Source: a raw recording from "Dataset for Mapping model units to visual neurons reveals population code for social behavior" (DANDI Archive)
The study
The authors ask how the types of lobula columnar (LC) visual neurons, which carry signals from the optic lobe to the central brain, together encode the sight of a female and guide male Drosophila courtship. They combine silencing of LC types, a neural network model and calcium imaging.

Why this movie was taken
It is one of many recordings made to measure visual responses in five types (LC6, LC11, LC12, LC15, LC17); the file does not say which type this is. A head-fixed 4-7-day-old male on an air-supported ball faced a screen on its right showing moving spots and an animated female; stimulus times are not recorded. Single-plane two-photon imaging shows GCaMP6f (brighter when calcium rises) in the massed axon terminals of one LC type in a right-hemisphere optic glomerulus. Left: fluorescence, fixed contrast. Right: smoothed rise above each pixel's 25th percentile in this clip, black 0 to white 21 raw units. The excerpt has 200 frames, about 0.3 s apart (0-59.7 s), each averaging 15 raw frames. Sideways motion was corrected and edges mirrored; depth motion and bleaching were not. Speckle is photon noise. Scale unknown; orientation may be rotated or mirrored.

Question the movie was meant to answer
Does calcium in these axon terminals change during the visual session, and if so, when and where?

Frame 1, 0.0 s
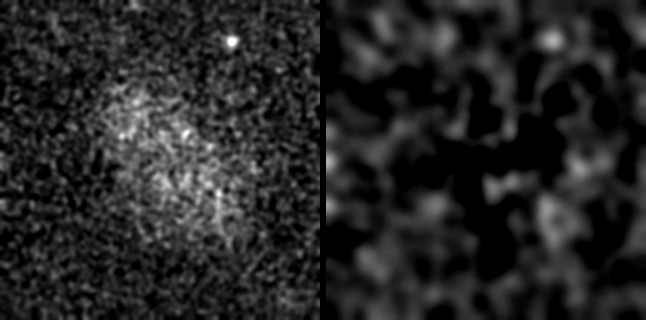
The axon terminals of one LC type lie packed together as an oblong optic glomerulus, and they are at or near rest in this frame. Each LC neuron gathers visual input with its dendrites in the lobula, and its axon runs to the central brain, where terminals of the same type converge and synapse onto central neurons. In other work, some LC types respond to looming and others to small moving objects, and in most types each axon spreads its boutons through the whole glomerulus, intermingled with the others (PMC5293491). When a terminal is depolarised, voltage-gated channels admit calcium, which triggers transmitter release and binds GCaMP6f. The reporter therefore tracks presynaptic drive, smoothed over a few hundred milliseconds, and pools many axons, so single cells cannot be told apart. The experiment asks whether moving spots or an animated female, seen by the male, recruit this population.

GCaMP6f fluorescence is dim in absolute terms, yet averages several times that of the surrounding neuropil, as expected from resting calcium and indicator expression. Much of the core sits at or below its own low baseline in the rise map, and the weak patches inside resemble those outside, so they are probably photon noise. A compact bright spot lies outside the glomerulus; one frame cannot show whether it is a labelled neurite, autofluorescence or noise. Nothing yet indicates a visual response.

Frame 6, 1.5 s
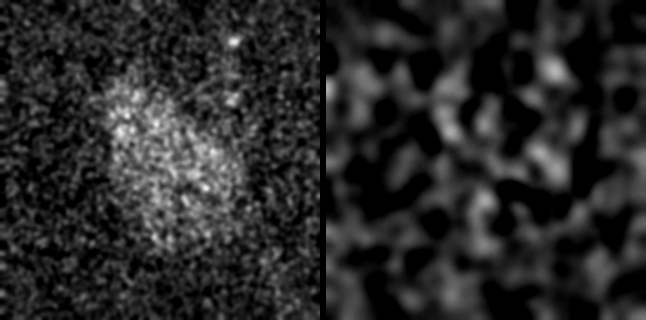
The LC terminals stay close to resting calcium over this 1.5 s, with no clear response. GCaMP6f fluorescence across the glomerulus looks slightly stronger and fuller than at the start, when its core sat at the bottom of its range, but the difference is small and uneven. Patches in the rise map change position from one frame to the next, and similar ones occur outside the glomerulus. Calcium in a strongly driven set of terminals would probably outlast one 0.3 s frame, because GCaMP6f takes a few hundred milliseconds to decay, so these patches fit photon noise better than local activity. A slight depth shift could also make the glomerulus look fuller.

The compact spot outside the glomerulus persists, which rules out photon noise. A fainter second spot near it comes and goes. They could be labelled neurites crossing the plane or autofluorescent bodies; neither shows a sustained calcium rise.

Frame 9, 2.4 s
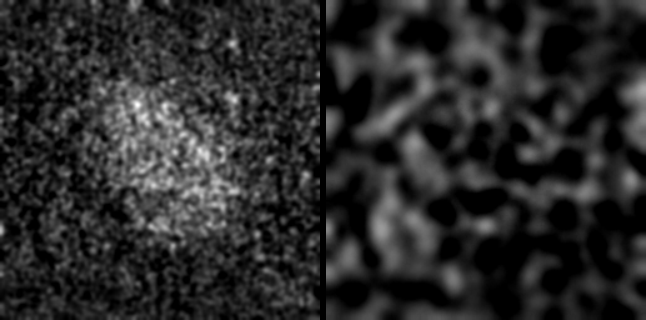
The LC terminals remain near resting calcium, and no group of them is clearly recruited. GCaMP6f fluorescence across the glomerulus holds about the same level, and the weak rises inside it move or vanish within one or two frames while equally strong ones appear outside. A visual drive shared by many axons should lift a connected part of the glomerulus above the surrounding neuropil for several frames, and none does. The male may not be seeing an effective stimulus yet, or only a few axons may respond, too weakly to emerge from photon noise.

The second spot beside the glomerulus now recurs at the same place, so it too is probably a real structure. Both spots are distinct through 2.1 s and dimmer at 2.4 s, while the terminals do not dim with them. A small depth movement of the brain could carry such small structures partly out of the plane, so their fading is not good evidence of falling calcium.

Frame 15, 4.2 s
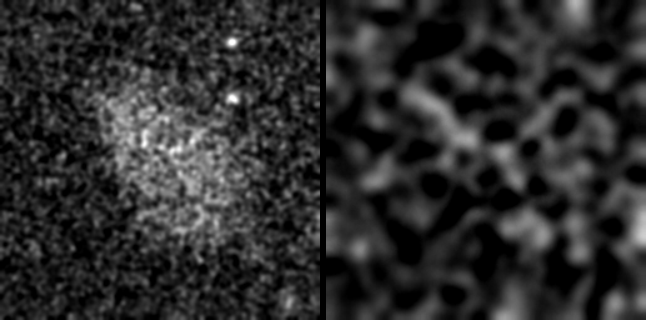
The LC terminals stay near resting calcium through 4.2 s, so no visual response is detectable yet. GCaMP6f fluorescence keeps the same level and oblong extent across the glomerulus. A somewhat stronger patch in its core at 2.7 s is not sustained at 3.0 s, and later patches appear in other places, with comparable ones in the surrounding neuropil. Axons driven together should leave a rise that decays over successive frames in one place; these do not. Weak or sparse firing in a few axons could still be hidden by photon noise.

The two spots beside the glomerulus brighten again by 2.7 s, so their dimming at 2.4 s was transient. They then fluctuate from frame to frame, sometimes together and sometimes not, while the terminals stay steady. Small movements through the focal plane plus noise probably explain much of this. Calcium changes in labelled neurites cannot be excluded, but neither spot shows a lasting rise.

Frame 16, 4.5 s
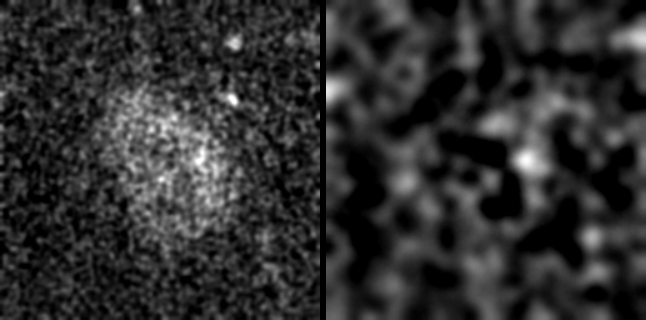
The LC terminals as a population stay near resting calcium, although one small part of the glomerulus may have brightened within the last 0.3 s. A compact patch on the flank nearer the two outside spots is now the strongest rise within it, and GCaMP6f fluorescence is brighter at the same place. It was not evident at 4.2 s. Much of the adjacent core sits at or below its own baseline, and the terminals taken together have not changed.

Such a compact rise is an unlikely form for visual drive. In most LC types every axon scatters boutons through the whole glomerulus, intermingled with its neighbours (PMC5293491), so even a few active axons should lift it diffusely. A single strongly loaded bouton cluster is conceivable, but photon noise is probably responsible: it is larger where resting fluorescence is higher, as here, and similarly strong patches appear at the borders of the field, outside the terminals. Real calcium should leave some signal in the same place in the next frame, because GCaMP6f decays slowly. The two outside spots persist without a clear rise.

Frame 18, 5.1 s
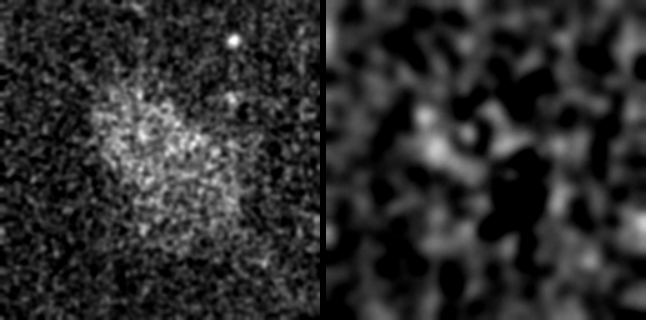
The LC terminals remain near resting calcium overall, and the possible local activation at 4.5 s did not last. By 4.8 s that flank has lost its rise, apart from a faint patch alongside no stronger than those outside the glomerulus, and at 5.1 s it and much of the adjacent core sit at or below baseline. GCaMP6f should probably have kept some signal for another frame after real calcium entry, so photon noise is now the better explanation.

At 5.1 s the terminals on the opposite flank, toward the end of the glomerulus nearer the outside spots, look somewhat brighter, with a patchy rise where only a weak band was present at 4.8 s. At the same moment the far end, the end farther from those spots, is about 14% dimmer than usual, so the glomerulus as a whole has not gained signal. Opposite changes at the two ends, a slight change in outline and a dimmer nearer spot beside a bright farther one are what a small tilt of the tissue would produce; drive to intermingled axons would not split this way.

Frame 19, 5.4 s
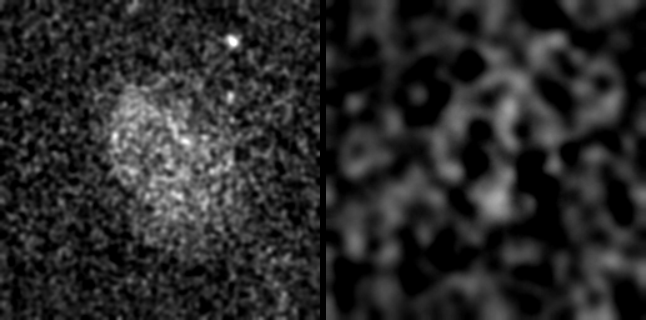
The LC terminals remain near resting calcium, and the patchy brightening at 5.1 s has not lasted. The part of the glomerulus that carried it, at the end nearer the outside spots, has lost its rise by 5.4 s, and part of it now lies at or below baseline. A modest new patch has appeared deeper, where terminals were at or below baseline 0.3 s earlier, but it is weaker than the one that just vanished. Successive rises in different places do not look like one set of axons loading with calcium and then clearing it, and the total signal stays level.

The edge of the glomerulus at that end has also drawn inward, making the whole structure about a tenth shorter than at 5.1 s, while the two outside spots hold almost the same positions. Axon terminals would not rearrange this fast, so the brain probably moved slightly in depth or deformed, bringing a different section of the terminals into the plane. Movement plus photon noise therefore explains the 5.1 s brightening better than a visual response.

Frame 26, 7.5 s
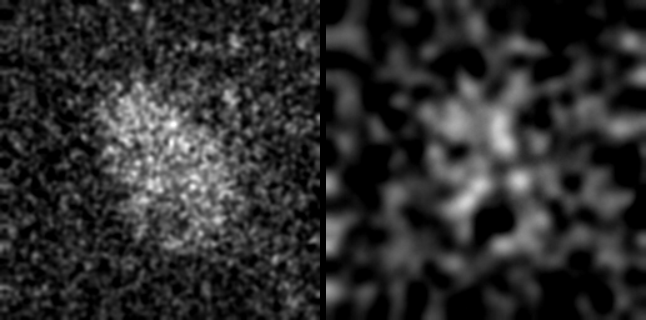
The LC terminals may be starting a shared calcium rise at 7.5 s, the first candidate that spans much of the glomerulus. From 5.7 to 7.2 s the rises inside it were isolated and changed place, including a compact bright one at 7.2 s, so they resemble the earlier noise. At 7.5 s several patches lift together through the core and toward both ends, and GCaMP6f fluorescence is brighter there while most surrounding neuropil is not. If this is calcium entry, many axons are probably being depolarised together, as a visual stimulus could do, but one part near the far end stays at or below baseline.

Depth movement is a serious alternative. The farther outside spot fades by 6.9 s while the nearer one brightens, then the nearer one also fades at 7.5 s, just as the terminals brighten. The plane may therefore have shifted into a more strongly labelled section. A rise that persists and decays over the next frames would favour calcium.

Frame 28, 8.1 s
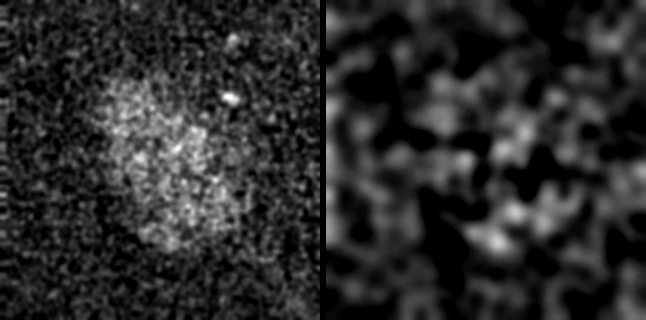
The LC terminals' shared calcium rise grows for one more frame and then decays, the clearest population event so far. With the surrounding signal subtracted, GCaMP6f fluorescence over the whole glomerulus stands about 14% above rest at 7.5 s, 18% at 7.8 s and 7% at 8.1 s, against frame-to-frame scatter of 3-4%. At 7.8 s the rise is largest at the end nearer the outside spots (about 26%), strong in the core and weaker at the far end (about 10%), while the surrounding neuropil does not brighten. Because most LC axons spread boutons through the whole glomerulus (PMC5293491), such a diffuse lift is what shared drive should look like, and its rise and fall within a second fits brief calcium entry. The patches left at 8.1 s, including those at the far end, are probably noise on the falling signal rather than drive passing to other axons.

Movement is still an alternative. The brain slipped sideways at 6.6-6.9 s, and the farther spot stays dim through the rise while the nearer one is bright at 7.8-8.1 s. However, the farther spot was dimmest at 6.9 s, with the terminals at rest, and was just as dim at 2.4 s without any lift. A depth shift alone therefore does not readily explain the brightness, and weak, brief depolarisation of many axons is plausible.

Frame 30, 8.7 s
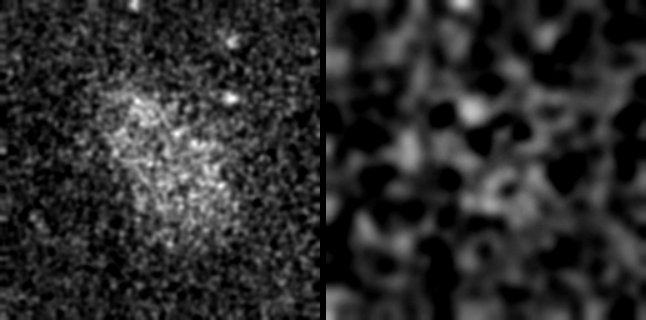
The LC terminals are settling back toward resting calcium but have not quite reached it. Averaged over the glomerulus, GCaMP6f fluorescence is still about 5-6% above rest at 8.4 and 8.7 s, down from 18% at the 7.8 s peak, and the remainder is spread through the core and far end. Each frame alone is close to the noise, but three successive frames above rest suit an indicator that is clearing calcium after a brief shared entry. The sharp patches within it shift position from frame to frame, with similar ones in the surrounding neuropil, so they are noise rather than separate groups of axons.

At 8.7 s a compact patch appears at the end nearer the outside spots, where fluorescence is also brighter. It was not evident 0.3 s earlier and needs to persist to count.

The nearer outside spot, bright since 7.8 s, peaks at 8.4 s while the farther one is dim, and another small spot strengthens at the border of the field by 8.7 s. The plane therefore probably has not returned to where it was, so part of the remaining lift could come from movement.

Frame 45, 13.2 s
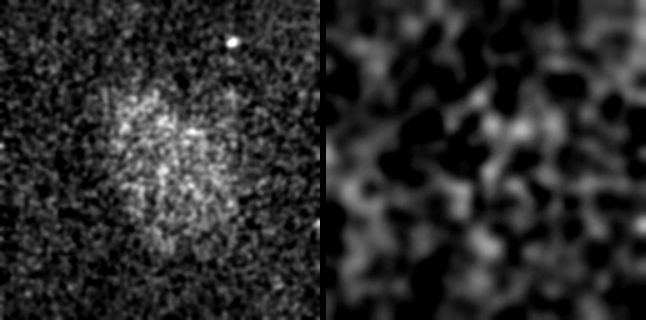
The LC terminals return to resting calcium and stay there for another 4.5 s, with no sustained shared drive. The compact rise at 8.7 s is not held in place: by 9.6 s the strongest patch at that end has shifted sideways, and by 10.2 s it is no longer distinct, so it does not count as a response. GCaMP6f fluorescence across the glomerulus then sinks slightly, with few rises at 11.7 s, and recovers by 13.2 s, a drift no larger than earlier flicker.

At 13.2 s several patches lift along the flank nearer the two outside spots, where fluorescence is also brighter, but much of the adjacent core remains at or below baseline and the terminals taken together are no brighter than at rest. The nearer outside spot, clear at 12.6 s, has almost vanished while the farther one stays bright, so a slight tilt or depth shift, or noise, is the likelier cause. Persistence, and spread through the glomerulus, would favour calcium.

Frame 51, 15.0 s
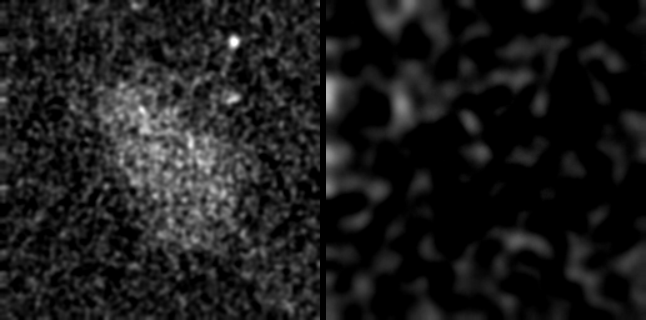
The LC terminals show a second brief rise that involves most of the glomerulus, from 13.5 s until it has faded by 14.7 s. With the surrounding signal subtracted, GCaMP6f fluorescence stands about 11% above rest at 13.5 s, then 9, 7 and 4%, reaching rest at 14.7 s. The flank nearer the two outside spots holds the most conspicuous patch at 13.8 s, but the core, the far end and the other flank are raised as well. A stepwise fall over about a second is what GCaMP6f would show as calcium clears after brief drive to many intermingled axons. Both outside spots stay within their usual range, so a depth shift is less evident here than at 7.5-7.8 s; the rise is small, however, and movement is not excluded.

Between 13.2 and 13.8 s the signal outside the glomerulus drops abruptly across the whole field and stays low. An equal step everywhere, including where no LC axon runs, cannot be their calcium; it is probably stray light being reduced, perhaps from the stimulus screen. It hides part of the rise and accounts for much of the quiet look at 15.0 s. The terminals are also about 8% below rest in that one frame, which is too brief to read as inhibition.

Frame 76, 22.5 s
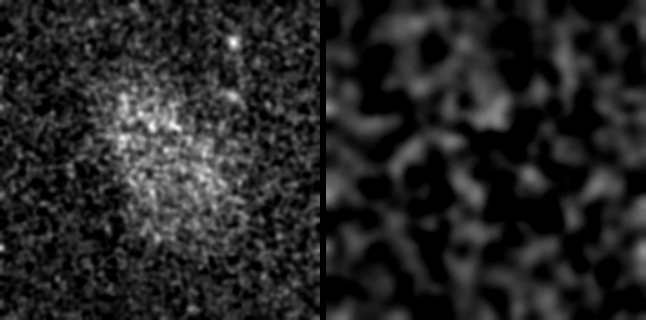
The LC terminals stay at resting calcium from 15.3 to 22.5 s, with no shared response. With the surrounding signal subtracted, GCaMP6f fluorescence averages within 1-2% of rest; a dip of about 10% at 18.0 s and a rise of about 9% at 19.2 s each last one frame, too short for calcium as this reporter would show it. Rises at 16.2 and 17.4 s are patchy and change place.

At 18.3-18.6 s the whole field brightens in one step and stays brighter, reversing the drop at 13.5-13.8 s. The glomerulus gains about as much absolute signal as the surrounding tissue, so its apparent recovery in the rise map is additive background, probably stray light, and not calcium. The two steps are about 5 s apart, which could reflect a change on the stimulus screen, although nothing here records it.

The connected band at 18.6 s, across the part of the glomerulus nearer the outside spots, appears with that step and also runs past the terminals to the nearer spot. It breaks up within a frame, and the nearer spot has almost faded by 20.1 s while the farther one stays bright. Noise on a brighter background, with some movement in depth, explains it better than drive to the axons. At 22.5 s only a compact patch remains near the same end.

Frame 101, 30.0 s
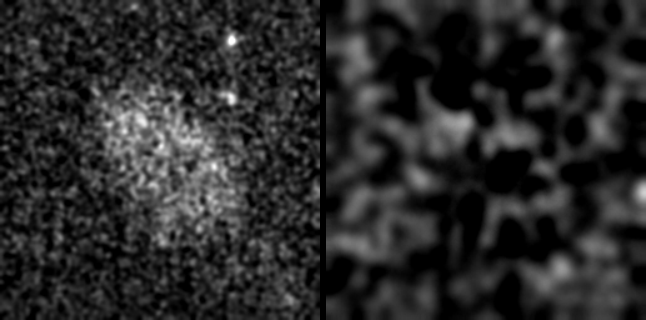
The LC terminals stay at resting calcium through this interval. The sharpest local rise, on the flank nearer the outside spots at 23.7 s, lies where a weaker patch was seen at 22.5 s, but it is absent just before and after, so it lasts a single 0.3 s frame. GCaMP6f could not clear a strong calcium load that fast, and most LC axons spread through the whole glomerulus (PMC5293491), so photon noise is the likely cause. The compact rise at 28.8 s, in the end nearer the outside spots, is equally brief and lies elsewhere.

At 24.0 s the whole field dims in one step, and at 28.5-28.8 s it brightens again, a low phase of about 5 s like that of 13.8-18.3 s. The terminals and the surrounding neuropil shift by nearly the same absolute amount, so the dark look at 26.4 s is mainly background, probably stray light, and not a fall in presynaptic calcium. The terminals themselves average only about 2% lower, within their scatter.

A thin strand leaves the far end and is clearest here at 24.9 s. It is probably the bundle of LC axons that supplies the glomerulus. The nearer outside spot brightens at 26.4 s while the farther one holds, so small movements in depth continue.

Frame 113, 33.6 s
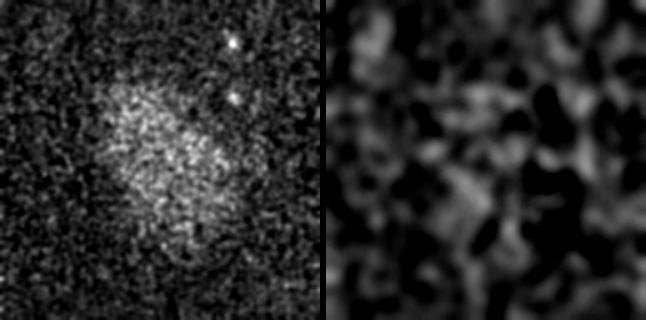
The LC terminals remain at resting calcium, and the candidate on the flank nearer the outside spots does not behave like a calcium transient. The patches at 30.6 and 31.2 s lie at different places along that flank, and each is a peak of one 0.3 s frame: the 31.2 s site is near rest at 30.9 s and below it at 31.5 s. That is not a build-up followed by the slower decay of GCaMP6f. Averaged over the glomerulus, fluorescence only flickers by a few per cent around rest. Since most LC axons intermingle throughout the glomerulus (PMC5293491), drive would be expected to lift more than one flank.

The nearer outside spot is faint from 30.6 to 31.8 s, while the farther one stays visible, so a small change of plane may have added to the flicker.

At 32.4 s the strongest patch is at the end opposite the far end, but it is not held at 33.0 s. From 33.0 to 33.6 s a broad, weak lift stays on the core and the flank away from the spots for three frames, while terminals on the opposite flank toward the far end are at or below baseline. It is the only one here to persist, but the glomerulus as a whole does not rise with it, so it is not evidence of a shared visual response.

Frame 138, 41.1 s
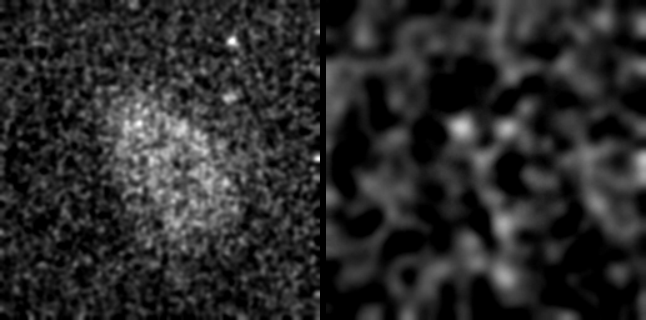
The LC terminals stay near resting calcium throughout, although the whole picture darkens and recovers. From 33.9 to 34.5 s the signal falls across the entire field, and at 39.0-39.3 s it returns, about 5 s later. Once this common shift is removed, the terminals average 3-4% above rest at 34.5-35.7 s, about 1% below it from 36.0 to 38.7 s and at rest from 39.3 s, all close to the noise. The dark core of 36.0-38.7 s is therefore not a loss of presynaptic calcium. This is the third such low phase, about 10 s after the last; light leaking from an alternating stimulus screen is a reasonable guess, but no stimulus record confirms it.

Compact rises appear at the far end at 37.2 s, then on the flank nearer the outside spots at 39.3 and 39.9 s, and near there again at 41.1 s with a second deeper in. Each lasts one frame, and between them the sites return to rest, so they do not show axons repeatedly loading with calcium. Photon noise suffices, and most LC axons would spread a real signal more widely. The farther outside spot dims briefly at 36.0 s, a sign of small depth movement.

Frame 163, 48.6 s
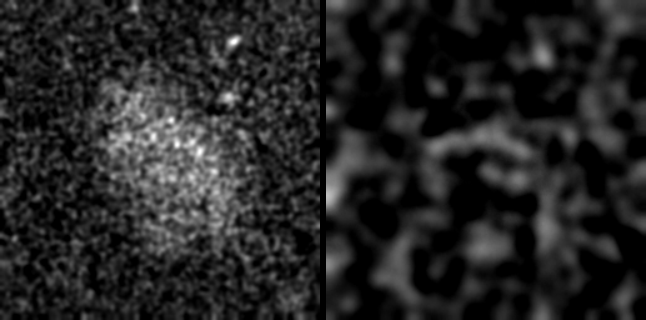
The LC terminals stay at resting calcium as a population, and the repeated local drive that 39.9 and 41.1 s might have suggested is not supported. A weaker patch lies between the two earlier sites at 42.3 s, but by 43.5 s much of that half of the glomerulus is at or below baseline. Averaged over the glomerulus, GCaMP6f fluorescence stays about 1% below rest, within its scatter.

The sharpest new candidate is a narrow streak at 45.0 s on the flank nearer the outside spots, toward the far end, with brighter fluorescence at the same place. It is absent 0.3 s before and after, too brief for a strong calcium load reported by GCaMP6f. The nearer outside spot is also at its faintest exactly then, so a labelled process moving briefly into the plane, or noise, is the likely cause.

Compact points at 45.9 s on the flank and at 47.7 s in the core are equally brief and lie elsewhere. At 48.6 s a thin, weak band crosses the glomerulus among brighter points, but similar rises lie outside, so only persistence would support it.

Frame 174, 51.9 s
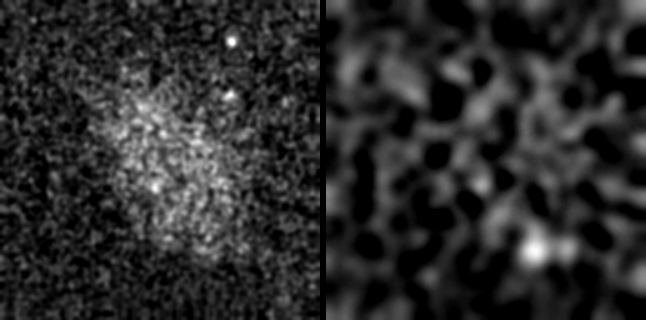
The LC terminals show no sustained shared calcium rise, but the far end brightens for a moment around 51.6-51.9 s. The weak band of 48.6 s is only partly held at 49.2 s, when the glomerulus as a whole is about 6% below rest. At 49.8 s the terminals are about 7% above rest, gone again at 50.1 s. Compact patches in the core at 50.4 and 50.7 s do not coincide.

At 51.6 s the terminals are again about 7% above rest and the far third about 15%; by 51.9 s this has fallen to about 2 and 6%, while a compact rise, among the strongest so far, sits on the far-end margin with a smaller one beside it. Brief calcium entry is possible. However, the brain slips sideways at 51.6-51.9 s, and the far tip reaches out by nearly a tenth of the glomerulus's length. The farther spot had dimmed at 50.4 and again at 51.6 s. Terminals sliding into a normally dim margin would produce such a rise there, so movement is probably the better explanation unless it persists and decays in place.

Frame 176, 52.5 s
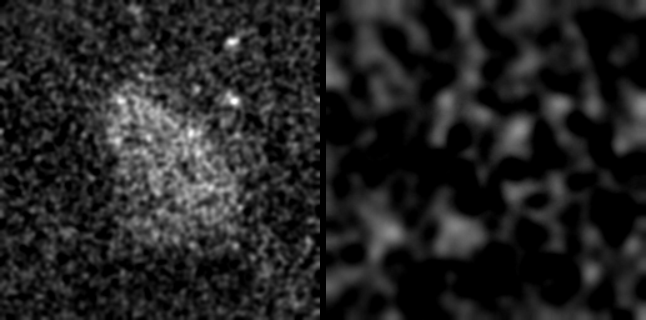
The LC terminals remain near resting calcium, and the suspected activity at the far end did not hold. Its compact rise is gone by 52.2 s, with only a weak strand nearby, and by 52.5 s that margin is mostly at or below baseline. GCaMP6f would probably have kept some signal there 0.3 s after calcium entry that strong. The glomerulus also draws back at that tip, so terminals shifting briefly into a normally dim margin, plus noise, explain the rise better.

By 52.5 s much of the core is at or below baseline, and the terminals taken together are at rest. A modest patch on the flank nearer the outside spots is held at nearly the same place from 52.2 s, and a new one on the opposite flank, toward the far end, is matched by one outside the glomerulus. Neither is stronger than the patches photon noise leaves in almost every frame. The nearer spot brightens as the farther one dims, consistent with continuing tissue movement, and no shared visual response appears.

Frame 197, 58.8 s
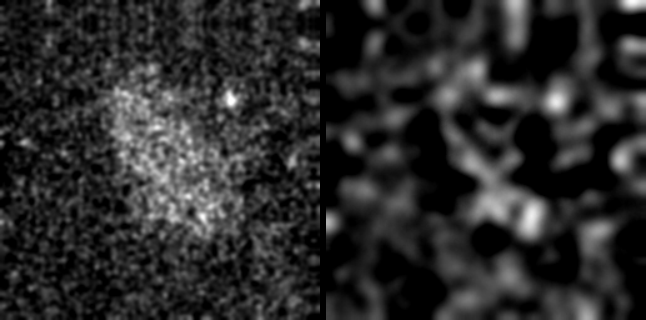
The LC terminals stay at resting calcium as a population until 58.8 s, while the brain begins its largest movement of the clip. At 52.8 s a band lifts across the core and toward the end nearer the outside spots, about 5% over the whole glomerulus, but it is gone one frame later. From 54.6 to 57.6 s compact points come and go in the core, including one at 55.8 s. The terminals together average no change, and the core only 2-3%, so this is not a sustained drive.

From 58.2 s the brain slides sideways, by up to an eighth of the glomerulus's length at 58.8 s. The farther outside spot fades at 58.2 s and is lost by 58.5 s, while the nearer one brightens, so the focal plane has shifted too. At 58.8 s paired patches light the far end, joined to a thin band through the core. They are matched by losses elsewhere: the flank away from the spots is about 12% up, the flank nearer them about 8% down, and the total is unchanged. The glomerulus is also about a tenth narrower. A different section of the terminals now in the plane explains this redistribution better than calcium entry. Other bright patches near the border of the field come from tissue or mirrored image brought in by the shift.

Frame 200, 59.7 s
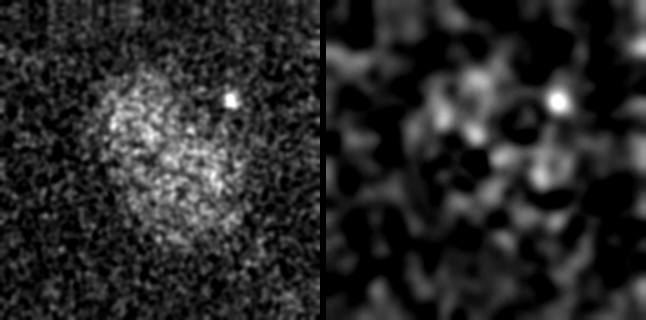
The LC terminals end the clip with a shared rise that begins at 59.1 s and has not ended by the last frame. With the surrounding signal subtracted, GCaMP6f fluorescence over the whole glomerulus goes from about 1% above rest at 58.8 s to 15% at 59.1 s, 11% at 59.4 s and 13% at 59.7 s. The far end is highest and falls from about 25 to 19 to 11%, while the core stays raised and the end nearer the outside spots is still about 14% up at 59.7 s. The sharp peaks within it move, but the general lift lasts through three frames, as it should if many intermingled axons were depolarised together and calcium was still elevated.

Movement is the main rival. The sideways displacement is still near its maximum at 59.1 s and is easing by 59.7 s. The nearer outside spot reaches its brightest at 59.4 s, the farther one remains lost, and the outline broadens again by 59.7 s. Yet the farther spot had already gone by 58.5 s with the terminals at rest, so the loss of that plane did not by itself brighten them. A shift further in depth, a calcium rise while the male moved, or both would fit. Over the minute, weak and brief shared drive is plausible, but no strong, sustained population response is evident; without stimulus times, no rise can be tied to vision.

